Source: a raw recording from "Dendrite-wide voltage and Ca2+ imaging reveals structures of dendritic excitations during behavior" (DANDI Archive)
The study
Neurons in mouse hippocampal CA2 carry an AAV-delivered pair of indicators, Voltron2 (loaded with JF608 dye) for voltage and GCaMP8m for calcium. They are imaged through an implanted prism, giving a side view of the dendritic tree, with a spinning-disk one-photon microscope while the mouse behaves.

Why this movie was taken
It is one of many recordings from several mice, collected to compare electrical and calcium signals across dendrites. This male C57BL/6J mouse was 127 days old. Only GCaMP8m is shown (488 nm excitation, brighter as calcium rises), not the 1 kHz voltage channel. Top: fluorescence, fixed contrast, gamma 0.7. Bottom: same field, dF/F against each pixel's 30th percentile in the clip, from -1% (black) to +19% (white), slow fading divided out and lightly smoothed. The clip is an excerpt, 0 to 57.52 s, 200 frames about 0.29 s apart, each averaging 12 raw frames (41.5 Hz), so fast events are blurred. Rigid motion correction was applied; leftover motion can outline edges and specks. No usable behaviour or reward times; scale not recorded. The excerpt was not chosen for its content and may be uneventful.

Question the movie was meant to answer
Does calcium change in the labelled dendrites during behaviour, and if so when, where and how widely?

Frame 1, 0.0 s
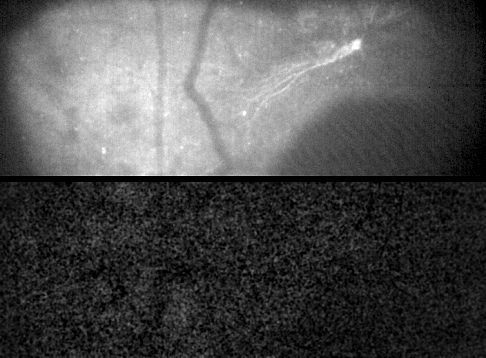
Two hippocampal CA2 pyramidal neurons probably lie side by side in this view through the prism: a compact, very bright cell body and, touching its apical side, a dimmer, elongated one. A bundle of long branches, probably their overlapping apical trees, runs away from the soma layer, and faint processes on the opposite side may be basal dendrites. Faint ring-shaped outlines nearby are probably further cell bodies. The hazy glow probably mixes out-of-focus labelled processes with tissue background, and the dark unlabelled bands crossing it are blood vessels, whose blood absorbs light.

In pyramidal neurons generally, synaptic input depolarises dendrites, and action potentials started near the soma can travel back into them. Voltage-gated calcium channels, and NMDA receptors where glutamate is bound, then admit calcium, which pumps and buffers clear over fractions of a second to seconds. GCaMP8m reports that calcium, so this movie can test whether rises fill a whole tree or stay within single branches, although 0.29 s averaging cannot resolve single spikes or the direction of spread.

For now the neurons are close to their resting calcium level. Somata and branches are visible through their standing GCaMP8m fluorescence, yet none stands out in the dF/F map, which holds only fine noise and weak diffuse patches over the background tissue. Quiet calcium does not exclude subthreshold voltage activity or sparse spiking.

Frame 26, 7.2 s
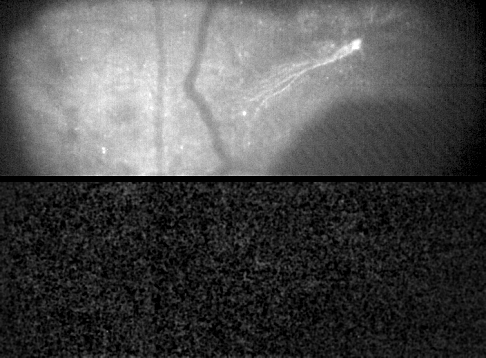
The CA2 neurons stay near their calcium baseline for these seven seconds: no soma and no apical branch forms a continuous outline in the dF/F map. A few faint specks near the somata and the far branches at 7.2 s are no stronger than the surrounding flicker, so I would not call them a local dendritic event. The cells probably fired little or not at all, since bursts in pyramidal neurons usually load soma and proximal dendrites with enough calcium for GCaMP8m to show. Isolated spikes or small synaptic inputs could still be lost in the averaging.

The only slow change lies in the tissue around the far vessels, where weak, broad patches shift during the first few seconds and then largely fade. They do not follow the neurons' branches, so they more likely reflect out-of-focus neuropil calcium, changing light absorption by blood, or slight tissue movement than activity in these cells.

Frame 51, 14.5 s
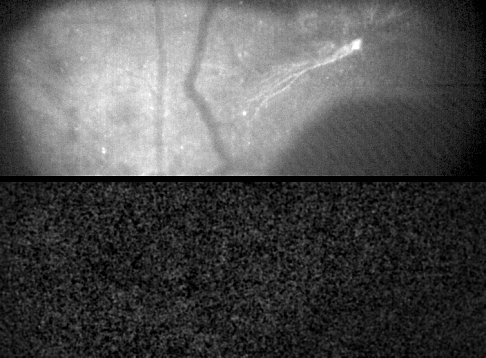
The CA2 neurons remain at calcium baseline through 14.5 s: somata, apical branches and the faint processes beyond the somata keep their standing GCaMP8m fluorescence, and none of them emerges from the dF/F noise. The faint specks along the far branches at 7.2 s do not persist or spread in the following seconds, which supports reading them as flicker. With neither a tree-wide rise nor one confined to a branch, the cells probably fired no sizeable burst and had no large dendritic calcium event, although brief transients may have been averaged away.

The tissue background on the far side of the vessels dims slightly around 9.5 to 11 s, then lifts weakly and broadly by 13.3 to 14.5 s. This change of at most a few percent ignores the neurons' outlines, so it is probably summed out-of-focus neuropil calcium, or a small shift in blood volume or focus; GCaMP8m alone cannot separate these.

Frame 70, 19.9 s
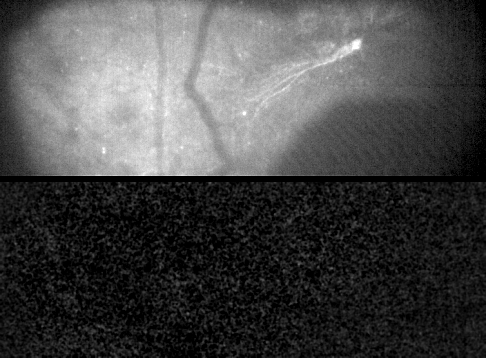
The CA2 neurons show no resolved calcium rise through 19.9 s. Their somata and apical branches keep their standing GCaMP8m fluorescence, but neither a whole-tree outline nor a single branch emerges in the dF/F map. Sustained bursting or a large dendritic calcium event is therefore unlikely, while sparse spikes and subthreshold input remain possible.

The surrounding tissue fluctuates again. The background beyond the vessels dims by 15.3 s and stays low for a second or two, then lifts weakly around 18.2 to 19.1 s and falls again by 19.9 s. During this lift, a faint elongated patch appears between the two vessels, running roughly parallel to the lower stretch of the bent one. That alignment makes a small change in vessel calibre, blood absorption or tissue position more plausible there, although calcium in out-of-focus neuropil could contribute. The repeated rise and fall without the neurons' outlines supports treating this background as separate from the cells' own calcium.

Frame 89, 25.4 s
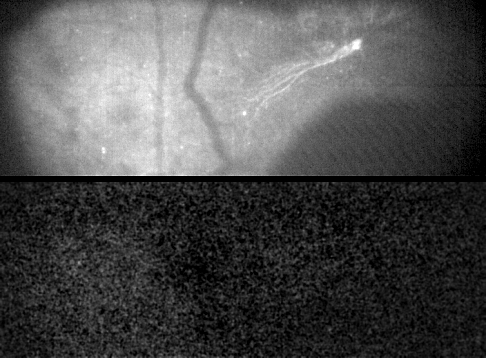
The CA2 neuron with the compact, bright soma shows the first candidate calcium rises of the clip: its soma brightens by a few percent at 22.5 and 22.8 s, falls back near baseline, brightens again at 23.7 s and is quiet by 24.0 s. The cell probably fired a few spikes or short bursts twice, letting calcium in through voltage-gated channels. The rise fills the outline of this soma without a dark opposite edge, so a sideways tissue shift explains it poorly, although a slight focus change remains possible. The dimmer soma beside it does not brighten.

No apical branch lights up with it. If the rises are real, dendritic calcium stayed too small to resolve here; weak or poorly propagating spikes could explain that, but thin branches over a bright background are also harder to read.

The tissue beyond the vessels follows a different course, dimming at 21.7 to 22.5 s and brightening broadly by 25.4 s, while the region around the bent vessel stays dark. This could be neuropil calcium, blood absorption or a shift in focus.

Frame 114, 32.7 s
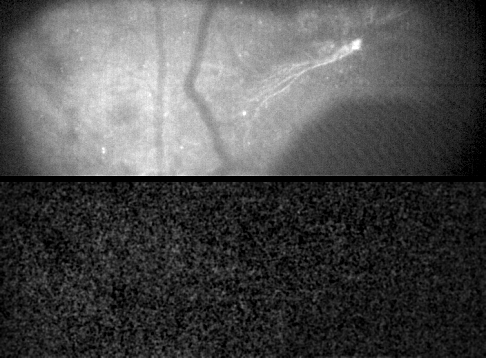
The CA2 neurons are back at calcium baseline and stay there through 32.7 s: the candidate rises in the bright soma do not recur, and no apical branch emerges from the dF/F noise. Any firing was probably too sparse to load soma or dendrites with resolvable calcium, and those two earlier rises remain unconfirmed.

The tissue beyond the vessels completes a slow cycle. Its background lift continues through 26.6 s, is strongest in diffuse patches at 27.7 s, and largely fades by 28.9 to 30.3 s. A rise and fall over several seconds could be summed neuropil calcium, but a change in blood volume or focus fits too.

As the lift fades, a small dim patch forms by 30.3 s, is clearest at 31.5 s and weakens by 32.7 s. It overlies a standing dark, rounded spot in the tissue, possibly an out-of-focus vessel. This match makes altered blood absorption or slight movement more plausible there than a drop in neuronal calcium.

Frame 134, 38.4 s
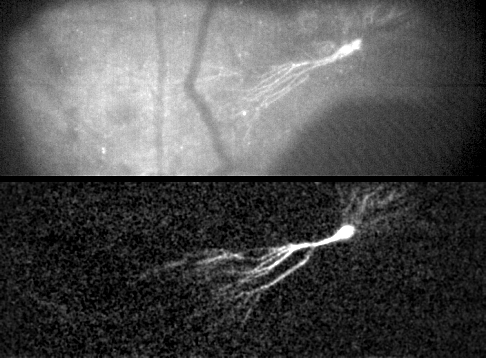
The dimmer of the two CA2 neurons now has the clip's first unmistakable calcium event, and it spans nearly its whole visible tree. Resting at 37.6 s, by 38.4 s its elongated soma, apical trunk, several daughter branches and the basal dendrites all stand out in dF/F. Thin apical branches light up past the bent vessel, while the tissue background does not rise with them, which rules out slight movement or neuropil as the main cause.

The neuron probably fired a strong burst: spikes travelling back into the dendrites would open voltage-gated calcium channels throughout the tree, perhaps helped by NMDA receptors or a dendritic plateau. Calcium alone cannot separate these, nor show where the event began. Soma and trunk saturate the map. The weaker distal and basal signal could mean less calcium entry, or thin processes diluted by background.

The neighbour with the bright soma stays quiet: the standing apical branches that are not part of the active tree do not brighten. Earlier, at 34.7 s, a small spot beside the bent vessel brightened for a single frame, too briefly to separate from flicker.

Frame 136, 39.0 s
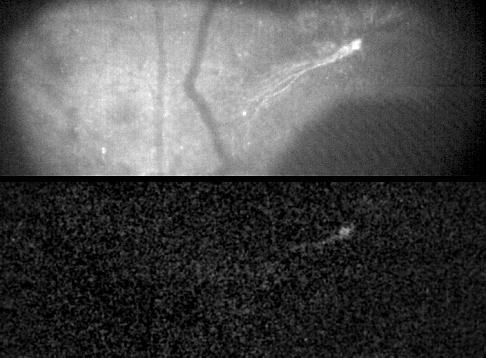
The CA2 neuron is clearing its calcium load rapidly, and by 39.0 s the event is almost over. Basal dendrites and distal apical branches have already sunk into the noise by 38.7 s, when soma, trunk and faint stretches of proximal branch remain; at 39.0 s only a weak soma and a trace of trunk are left. The burst was therefore probably brief, with little or no firing to sustain it afterwards.

Thin dendrites have much membrane for their volume, so pumps and exchangers can empty them faster than the soma. The trunk near the soma keeps about a third of its rise at 38.7 s, whereas proximal branches and basal dendrites keep about a tenth or less, so their weaker start alone does not explain the order. GCaMP8m's non-linear response (Hill coefficient about 2, PMC10060165) may exaggerate the difference. The fading is not evidence of calcium travelling toward the soma.

Some persistently bright apical processes do not match the active branches. They run to the bright soma, whose neuron stays quiet.

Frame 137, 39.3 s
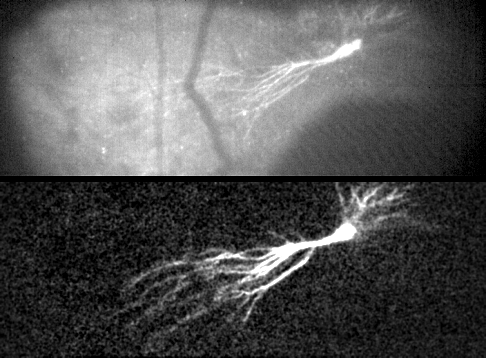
The CA2 neuron fires again before it has fully recovered, and this second calcium event is larger and wider than the first. At 39.0 s only a weak soma and a trace of trunk remained. One frame later the soma, trunk and most proximal apical branches saturate the map, along with short side branches off the trunk and several basal dendrites. Fine distal apical branches light up beyond both vessels, while the surrounding tissue stays dark.

Since little of the first load was left, simple summation cannot explain the size. The cell probably fired a longer or denser burst, perhaps with a dendritic plateau, opening calcium channels through most of the tree. GCaMP8m's non-linear response to residual calcium may exaggerate the difference.

Soma and dendrites rise within the same 0.29 s, so the starting point is unresolved. The distal fading could be weaker calcium entry or dilution by bright background.

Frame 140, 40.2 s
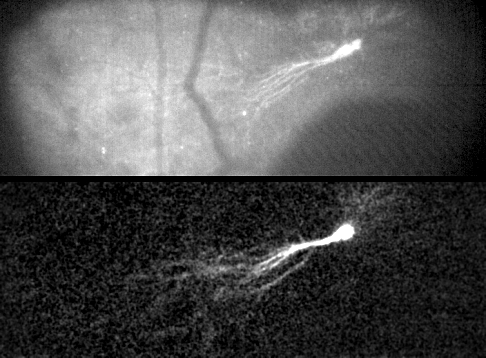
The CA2 neuron is probably still admitting calcium through 40.2 s, but into a shrinking part of its tree. The trunk near the soma falls only from 39.3 to 39.6 s and then holds, about 20 to 22% above rest, whereas after the first event it lost two thirds of its rise in one frame. Most branches are still outlined at 39.6 s. The terminal fork of the lowest apical branch is nearly lost by 39.9 s, and by 40.2 s the basal dendrites and distal apical branches are only faint traces, while soma and trunk still saturate the map.

Continued spiking or a weakening dendritic plateau would explain a held trunk beside fading branches, because later spikes often invade distal branches less well. In cortical pyramidal neurons, low-frequency back-propagating spikes likewise lose their dendritic calcium signal with distance (PMC6974354).

The lowest branch saturated at 39.3 s yet is dim by 40.2 s beside the held trunk. Faster extrusion from thin dendrites could add to this contrast, and GCaMP8m's non-linear response may sharpen it.

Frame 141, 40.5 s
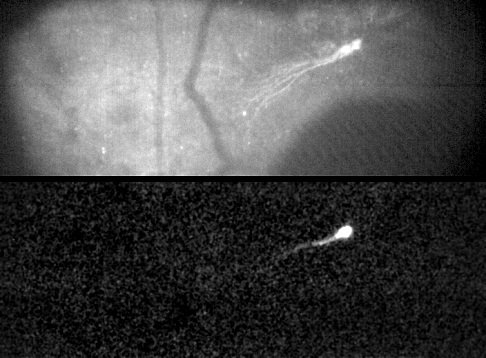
The CA2 neuron empties its dendrites abruptly in this one frame, leaving calcium high mainly in the soma. At 40.2 s the trunk and parts of the proximal apical branches still saturated the map; by 40.5 s the branches and basal dendrites are lost in noise, and the trunk has dropped to a weak signal that fades with distance from the still-saturated soma.

The trunk near the soma falls from about 22 to 6% above rest, the same steep loss as after the first event. Dendrites that can clear this fast would not have stayed lit from 39.6 to 40.2 s without further calcium entry, so this drop supports continued spiking or a fading plateau over strained pumps. Firing then probably stopped or slowed around 40.2 s. GCaMP8m's non-linear response, which can steepen apparent decay, keeps this tentative.

The soma-to-trunk gradient fits faster extrusion where membrane is large relative to volume. A larger somatic load or less background dilution there could also produce it.

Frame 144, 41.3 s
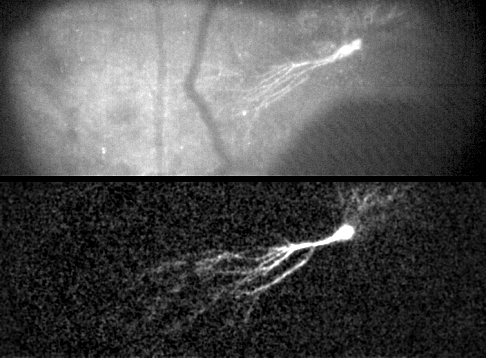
The CA2 neuron resumes firing almost at once, and this third calcium event builds in steps, whereas the first two each rose within about one frame. At 40.8 s calcium climbs again along the trunk and faintly into the nearest branches. By 41.0 s several proximal apical branches are outlined and the lowest one is just visible. By 41.3 s soma, trunk and proximal branches saturate the map, with basal dendrites and apical branches past the bent vessel also lit.

This outward order is too slow for a single spike, which invades dendrites within milliseconds, and calcium diffusion could not cover such distances. Probably a few spikes came first, then denser bursts, which carry more calcium into thin branches, perhaps with a dendritic plateau. Weaker branches did not simply cross detection later: from 40.8 to 41.0 s the trunk near the soma did not rise further (about 10, then 8%), while the branch point went from nothing to about 6% and basal dendrites also rose. Each step was therefore probably a separate, wider episode of entry within one bout.

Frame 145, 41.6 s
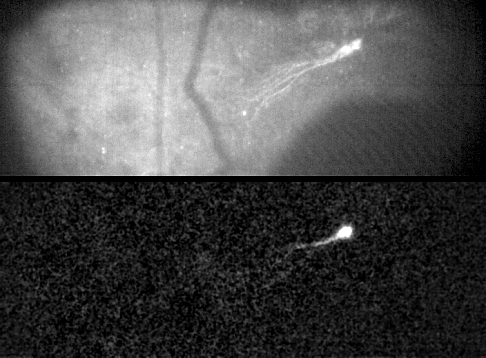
The CA2 neuron stops loading its dendrites with calcium, and the third event collapses within one frame. At 41.3 s the proximal branches saturated the map and fine apical and basal dendrites were lit. By 41.6 s nearly all of these are lost in noise, leaving a saturated soma and a trunk signal that weakens with distance from it and fades out near the main branch point.

This closely repeats the state at 40.5 s, so fast dendritic clearance looks like a regular property of this cell: its branches fall below detection within about 0.3 s once strong entry ends. That strengthens the view that continued firing or a plateau held them up from 39.6 to 40.2 s. The burst probably ended near 41.3 s, although sparse spikes could still be feeding the soma.

The soma again outlasts the dendrites, as expected if its smaller membrane-to-volume ratio slows extrusion. Its clipped signal still hides whether it is already falling.

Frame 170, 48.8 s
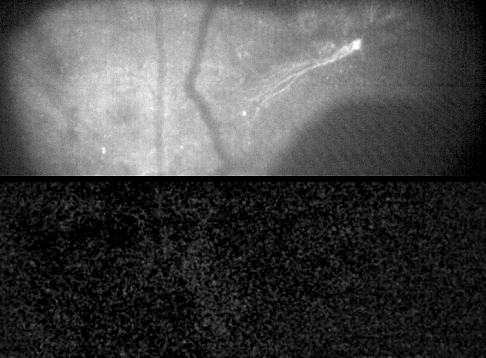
The active CA2 neuron ends its bout of bursts and returns to calcium baseline. Its somatic signal, still clipped at 41.6 s, is only a modest patch by 42.8 s, when the trunk is already lost in noise. It is barely detectable at 43.9 s and gone by about 45.1 s. The soma thus takes two to three seconds to clear what the branches lost within a frame or so. Its large volume and relatively little membrane favour slow clearance, but geometry alone is not enough: after the first event this same soma more than halved within one frame, whereas from a similar level it now takes about twice as long. Load accumulated over repeated bursts, slowed extrusion or a few late spikes probably prolonged the tail.

A faint patch over this soma with thin streaks beside the branches at 47.7 s is gone by 48.8 s. Slight movement of sharp edges could produce this, so it is not a convincing event.

The bright neighbouring soma shows no resolved rise. By 48.8 s the tissue dims beyond the vessels and lifts weakly along the bent vessel, which again suggests blood absorption or movement more than these neurons' calcium.

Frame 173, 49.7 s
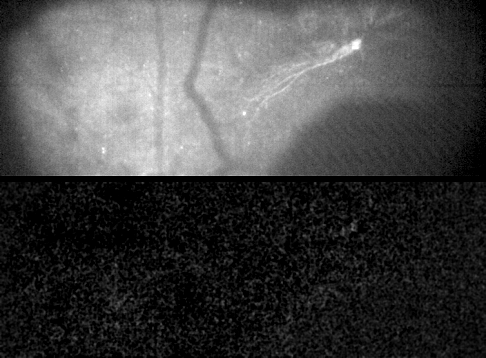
The CA2 neurons stay near their calcium baseline until 49.4 s. At 49.7 s a small, weak patch then appears on the apical edge of the bright soma, with a fainter speck over the dimmer soma that burst near 38 to 41 s. The location fits a few spikes letting calcium in through voltage-gated channels around the bright soma, perhaps with slight activity in its neighbour. No apical branch or basal dendrite is outlined, so this is nothing like the tree-wide bursts. With only one frame to go on, and sharp somatic edges that exaggerate slight movement, it is a candidate rise that needs to persist or grow.

The tissue beyond the vessels stays dim through the interval, while the weak lift along the bent vessel is gone by 49.4 s. By 49.7 s a faint, diffuse lift lies near the standing dark spot there. These background shifts come and go without following the neurons, so altered blood absorption, slight movement or out-of-focus neuropil remain the likelier sources.

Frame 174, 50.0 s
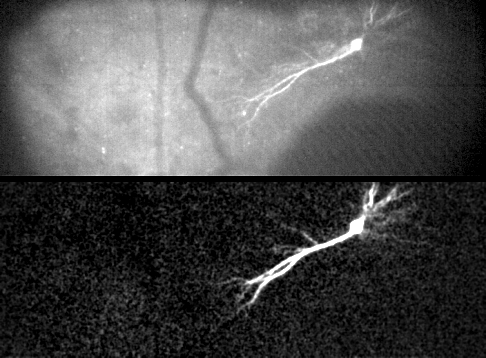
The CA2 neuron with the bright soma fires a strong burst, and calcium fills most of its visible tree within one frame. Soma, trunk, the main apical branches and parts of the basal dendrites saturate the map, and short side branches off the trunk are lit more weakly. Backpropagating spikes probably opened voltage-gated calcium channels throughout, perhaps with a dendritic plateau. This is not the neuron that burst near 38 to 41 s: the lit branches follow a different tree, and branches belonging only to the earlier cell stay at baseline. Two touching neurons therefore burst at different times, so each must have had its own input or threshold.

The apical signal fades short of the bent vessel, whereas the neighbour's reached past it at 39.3 s. This tree may leave the focal plane sooner, carry less calcium into its distal branches, or be hidden there by the bright background.

The weak patch on this soma at 49.7 s now looks more like a real onset: either a few spikes before the burst, or its first moments diluted by averaging. Tissue background rises far less than the cell.

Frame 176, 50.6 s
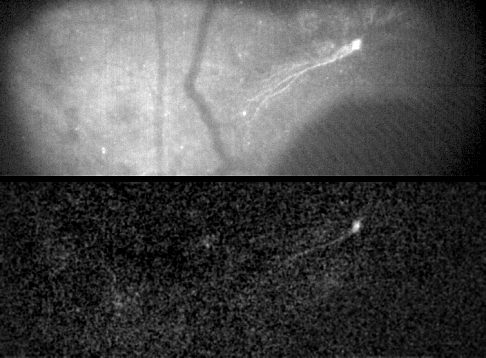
The bright CA2 neuron clears its calcium load without firing strongly again. By 50.3 s its short side branches have vanished and the basal dendrites are much weaker, while the trunk and main apical branches remain lit beside a saturated soma. By 50.6 s only a modest somatic signal and a faint trunk are left. The trunk keeps over a third of its rise at 50.3 s and the side branches almost nothing, which fits faster extrusion where membrane is large for the volume. The steep fall suggests one brief burst.

Other elements now become active around it. At 50.3 s a thin process lights up for one frame, starting beside the lower bent vessel and running away from it. Its narrow course and rapid loss fit brief calcium entry in a dendrite or axon of another cell better than movement of the vessel edge. A rounded, diffuse patch below the trunk, possibly an out-of-focus cell body, brightens at 50.3 s and weakens by 50.6 s, as diffuse patches appear beyond the vessels. At 50.6 s a small spot also lights beside the bent vessel. Shared network input could explain this clustering, but the cells' wiring is unknown.

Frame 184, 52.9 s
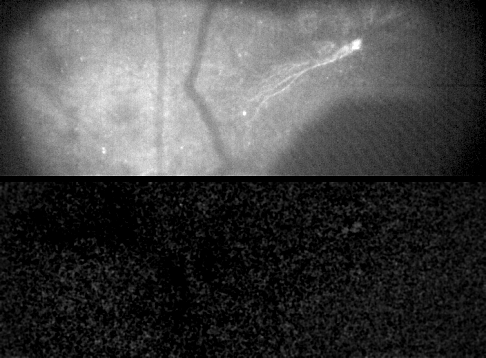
A third neuron probably becomes active as the bright one recovers. At 50.9 s the bright soma is only a weak spot and its trunk no longer stands out, yet a compact patch apical to both burst-firing somata brightens, overlying a faint ring-shaped cell body. A thin branched process lights up across both vessels at the same time, and a fainter stretch seems to link the two. Neither burst-firing tree follows this course.

This process already had a small active spot beside the bent vessel at 50.6 s, one frame before the patch clearly rose, and a spot appeared at that site for one frame at 34.7 s. Its far part also outshines the stretch near the patch, despite brighter background there. Local synaptic input or a dendritic spike may therefore have contributed; in CA2 neurons, entorhinal input to distal dendrites can trigger local sodium spikes that drive firing (PMC4270080). Alternatively, the link is deeper or blurred, or the process belongs to another cell.

By 51.5 s the branches are gone, leaving a weak patch at the third cell body and diffuse background patches that fade by 52.0 s. The faint spots at 52.9 s, one over each burst-firing soma, are too weak to call firing.

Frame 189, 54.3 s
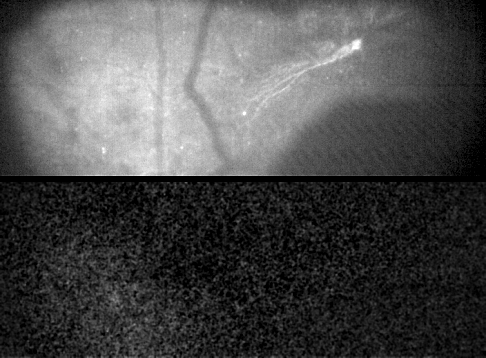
The CA2 neurons stay near their calcium baseline through 54.3 s. The faint spots over the two burst-firing somata at 52.9 s do not grow, and a thin streak across these somata at 54.1 s is gone one frame later. A few spikes could leave so weak a trace, but slight movement or refocusing of these sharp-edged cell bodies could look similar. The probable third cell body and the branched process are also quiet, so none of the three cells follows its burst with another.

The tissue beyond the vessels does change. A weak patch appears at 53.2 s over or beside the standing dark, rounded spot, persists, and is joined by a broad, diffuse lift by 54.3 s. The same place dimmed near 31 s, so a signal that swings both ways there fits changing blood absorption or focus around an out-of-focus vessel. The slow build-up over about a second also allows summed neuropil calcium, and GCaMP8m alone cannot decide between them.

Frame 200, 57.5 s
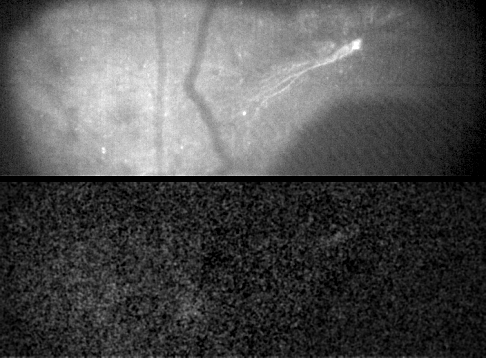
The dimmer CA2 neuron, which burst near 38 to 41 s, probably fires a few spikes near the end of the clip, loading only its soma and proximal trunk with calcium. A weak streak covers both at 56.4 s, is gone by 56.9 s, and returns fainter, mainly along the trunk, at 57.5 s. No distal apical branch or basal dendrite joins it, so calcium entry was far smaller than in the tree-wide bursts. The streak has no dark opposite edge, so a sideways shift explains it poorly, but a small focus change or overlap with the bright neuron's trunk remains possible.

The background lift beyond the vessels breaks into separate patches. The one near the dark, rounded spot is strongest around 55 to 56 s and then fades, while another between the two vessels appears at 56.1 s and lasts to 57.5 s. These staggered courses argue against a single focus or blood-volume change, making local out-of-focus neuropil calcium more plausible than I allowed, although local vessel changes remain possible.

Overall, the clear calcium events of the two main neurons are brief and tree-wide; the weaker, restricted ones remain provisional.

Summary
CA2 pyramidal neurons admit calcium through voltage-gated channels, perhaps also NMDA receptors, during strong firing; pumps and buffers then clear it, as GCaMP8m reports. For 38 s the labelled cells stayed near baseline, apart from small, doubtful rises in the bright soma at 22.5 and 23.7 s. From 38.4 to 41.3 s the dimmer of two touching neurons produced three calcium events through soma, trunk, apical and basal dendrites, probably bursts. Its dendrites emptied within about a frame (40.5, 41.6 s), while its soma took until about 45 s.

At 50.0 s the bright-soma neuron had its own tree-wide event, while branches belonging only to the first cell stayed at baseline. Within the next second a thin process, a third cell body and a branched process were probably active too. Weak signals in the dimmer neuron's soma and trunk at 56.4 and 57.5 s remain provisional.

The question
Partly answered. Dendritic calcium clearly changes: tree-wide rises appear at 38.4, 39.3 and 41.3 s in one neuron, reaching fine branches past the bent vessel, and at 50.0 s in its neighbour, fading short of that vessel. Spatial extent varied within a bout: calcium entry shrank toward the trunk from 39.6 to 40.2 s and widened outward from 40.8 to 41.3 s. The thin process at 50.3 s and the branched one at 50.9 s are the best candidates for restricted events, but their parent cells are uncertain. Distal limits may reflect weak calcium entry, focal plane or bright background. The movie cannot link events to behaviour, locate their origin within 0.29 s, or identify the underlying voltage.

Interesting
1. Two touching neurons burst separately. Branches unique to the bright cell changed by no more than about 1% from 38 to 41 s but by 18% at 50.0 s, and those of the dimmer cell did the reverse. This could mean different inputs or excitability. Very sure of the separation, not of its cause; compare their voltage traces.

2. Calcium held in one cell's trunk, about 20 to 22% above rest, from 39.6 to 40.2 s while its thin branches faded; trunk and branches then collapsed in a frame. Spikes that invade the distal tree less and less, or a shrinking plateau, could do this. CA2 spines are reported to extrude and buffer calcium strongly (PMC6001268). The pattern is clear, the cause uncertain; align unsaturated 41.5 Hz traces by compartment with the voltage.

3. One spot beside the bent vessel was active at 50.6 s, just before the third cell body, and perhaps alone at 34.7 s. A local dendritic spike or clustered input is possible, or another cell's process. The cluster of events from 50.0 to 51.5 s also hints at shared input, such as the sharp waves that start in CA2-3 (PMC12589087). Low confidence; trace the process in a volume stack and test against the voltage channel.

